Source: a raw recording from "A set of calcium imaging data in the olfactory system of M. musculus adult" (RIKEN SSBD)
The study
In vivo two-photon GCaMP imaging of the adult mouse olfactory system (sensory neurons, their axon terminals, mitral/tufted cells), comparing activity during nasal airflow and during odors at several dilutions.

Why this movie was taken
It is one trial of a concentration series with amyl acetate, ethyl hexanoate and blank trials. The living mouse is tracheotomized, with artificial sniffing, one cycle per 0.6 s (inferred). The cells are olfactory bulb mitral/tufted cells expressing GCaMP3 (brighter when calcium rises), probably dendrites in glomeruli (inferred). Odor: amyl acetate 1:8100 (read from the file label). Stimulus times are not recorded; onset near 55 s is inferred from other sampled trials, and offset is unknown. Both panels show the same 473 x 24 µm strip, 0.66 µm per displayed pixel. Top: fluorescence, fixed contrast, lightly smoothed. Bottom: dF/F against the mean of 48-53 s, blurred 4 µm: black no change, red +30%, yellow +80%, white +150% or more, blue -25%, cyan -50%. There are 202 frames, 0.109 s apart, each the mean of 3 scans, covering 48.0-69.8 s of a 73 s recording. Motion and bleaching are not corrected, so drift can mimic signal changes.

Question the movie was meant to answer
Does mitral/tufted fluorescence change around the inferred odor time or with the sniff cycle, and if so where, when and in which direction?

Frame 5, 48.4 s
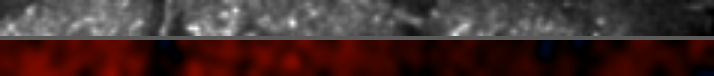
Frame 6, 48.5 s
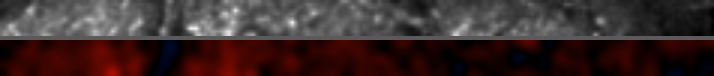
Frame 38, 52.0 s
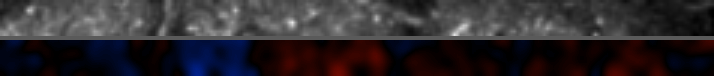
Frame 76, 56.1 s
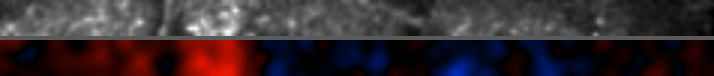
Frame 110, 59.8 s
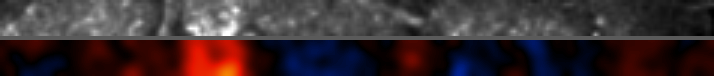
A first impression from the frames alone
Loss of calcium in the middle and far neuropil begins before the excited patch rises. From about 55.2 s the middle neuropil and the dendrites beyond the second gap miss their usual sniff recovery and sink to about 10% below baseline by 55.9 s. The patch starts its sustained rise only at about 55.6 s and steps up again near 56.3 s. Lateral inhibition driven by this patch cannot start before the patch is active. Possible sources are fast-responding glomeruli outside the strip, a brief airflow change when the valve switches, or a local depth shift. The blank falls only 3-4% over the following seconds, so part of the loss may be mechanical or airflow-driven. Separating an airflow-switch component from odor inhibition would affect how every decrease in this dataset is read.

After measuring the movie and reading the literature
First odor sniff cancels part of sniff signal
When odor arrives, parts of the imaged strip of mouse smell-center tissue skip one normal sniff-linked rise in calcium, in about the same sniff in which a strongly excited patch lights up, and these recordings cannot show that the loss comes first.

The claim that the loss precedes the patch could not be established. With the same onset fit for every region, the lag in this movie is unresolved (the patch fit fails; intervals run from -0.30 to about +0.15 s), and it is resolved in favour of loss first in 0 of 4 odor movies. In ethyl hexanoate 1:300 the patch clearly rises first. Against this, a simple threshold map orders loss before patch in 3 of 4 movies, but the patch fluctuates about three times more, which delays its threshold.

The loss itself is real. Before odor, M/T tissue brightens with each artificial sniff, every 0.60 s. In the sniff centred at 55.63 s, middle and far tissue rise only 3.1% and 2.1%, below all 11 pre-odor rises (minima 9.5% and 8.2%), and 18 of 42 tiles do the same. The decline from 55.2 s is mostly the trough after a normal sniff; excess loss begins at about 55.34-55.49 s, and the raw patch climbs from -13% to +30% between 55.49 and 55.70 s. Loss and excitation share a sniff. Three-scan averaging and slow GCaMP3 blur their order but could not erase a whole rise.

Far and middle skip a rise in 4 of 4 odor trials, the middle marginally in ethyl hexanoate 1:100. The left tissue skips in 3 of 4, not in this movie, and is excited one or two sniffs later. The single blank is cleaner, though its far tissue once dips to 9.5%, below its earlier minimum of 13.1%.

The cause is untested. Fast inhibition recruited by an early odor sniff is most likely (about 55%): gap 2 keeps its rise in 4 of 4, and the patch exceeds all its earlier rises in both amyl acetate trials. Periglomerular cells respond before most mitral cells (PMC6597857), and early glomeruli suppress later ones after 30-60 ms (PMC12236928), so patch-linked or off-strip inhibition is not excluded by these times.

A brief airflow disturbance at valve switching (about 25%) gains from the breadth of the skip, from every region being low at 55.49 s, from the blank's small dip and from the ordinary-sized patch rises in both ethyl hexanoate trials. It is weakened by gap 2, by the left tissue's normal rise here and by the long-lasting far loss. Direct inhibition of sensory neurons and a depth shift remain possible; detail loss exceeds brightness loss, which is ambiguous.

The source paper was not found. What may be new is narrow: one skipped sniff response in tissue soon to be excited, one mouse, one trial per dilution.

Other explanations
1. Brief airflow loss or delay at valve switching (about 25%). For: breadth of the skip (25-30 of 42 tiles in three movies), all regions low at 55.49 s in Aa8100, small far dip in the blank. Against: gap 2 keeps its rise in 4 of 4, left keeps its rise in Aa8100 (18.3%), patch exceeds its pre-odor maximum in 2 of 4; far loss lasts many sniffs in Ehx100/300. Blank valve behaviour unknown, so not excluded.
2. Direct odor inhibition of sensory neurons' airflow response (about 10-15%, may coexist). Needs no lead glomerulus. No terminal imaging here.
3. Loss truly precedes excitation in the patch (<=10%). For: a check tile order in 3 of 4; Aa2700 fit lag +0.14 to +0.22 s. Against: those intervals include zero; Ehx300 reversed; Ehx100 fit gives the patch earlier, interval reaching zero. Even if true it would not exclude inhibition from glomeruli outside the strip.
4. Motion (about 5%). Lateral shift normal in Aa8100 (<=0.15 px), up to 0.3 in Aa2700 and 0.2-0.35 in Ehx100. Fine detail drops more than mean brightness (-34% vs -15% middle), which is what defocus would do, but detail also tracks brightness in ordinary sniffs (r 0.85-0.98 except Ehx100 far 0.26), so undecided.
5. Bleaching: rejected, loss takes one sniff and reverses.

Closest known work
Nearest: PMC12236928 (passages opened): in mice, M/T cells of later glomeruli are suppressed by earlier-activated ones about 30-60 ms after inhalation or activation. Same: fast broad within-sniff suppression. Differs: light/odor responses of identified daughter cells, not loss of the odorless sniff-linked rise.
PMC6597857 (passages opened): artificial inhalation; median periglomerular latency earlier than 94% of mitral cells; inhalation-linked suppression in some M/T cells. Differs: 0.25 Hz, suppression rare.
PMC4919110 (passages opened): feed-forward periglomerular inhibition proposed for odor-evoked mitral hyperpolarization. Differs: whole-cell, monoclonal-nose mice.
PMC11908152 (passages opened): excited and suppressed M/T glomeruli coexist and covary with concentration. Differs: awake, no onset-order test. Its references list Inagaki et al. 2020 on widespread sensory-neuron inhibition (not opened).
PMC7335155 (search opening only): odor antagonism in sensory neurons.
Left as possibly new: the skipping of one sniff-linked rise at odor onset in tissue that includes a region (left) excited soon after. Not compared with the unseen source paper.

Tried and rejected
Z-threshold tile order: favours loss first in 3 of 4, rejected as proof because patch noise is threefold. Matched ramp fit: failed for the patch in Aa8100 and at the search edge in Ehx100 and nearly so in Ehx300 timing window allowed by the search, so only the sign in Ehx300 is used, supported by its raw 35% rise one sniff earlier. Patch rise as proof of airflow in all four trials: narrowed to the two amyl acetate trials. Clean blank: narrowed, far dips to 9.5% once. Sniff-clock reset: no general phase shift (left lags up to 0.06 s). Fine-detail loss as a defocus test: undecidable. Ten searches did not locate the source paper.

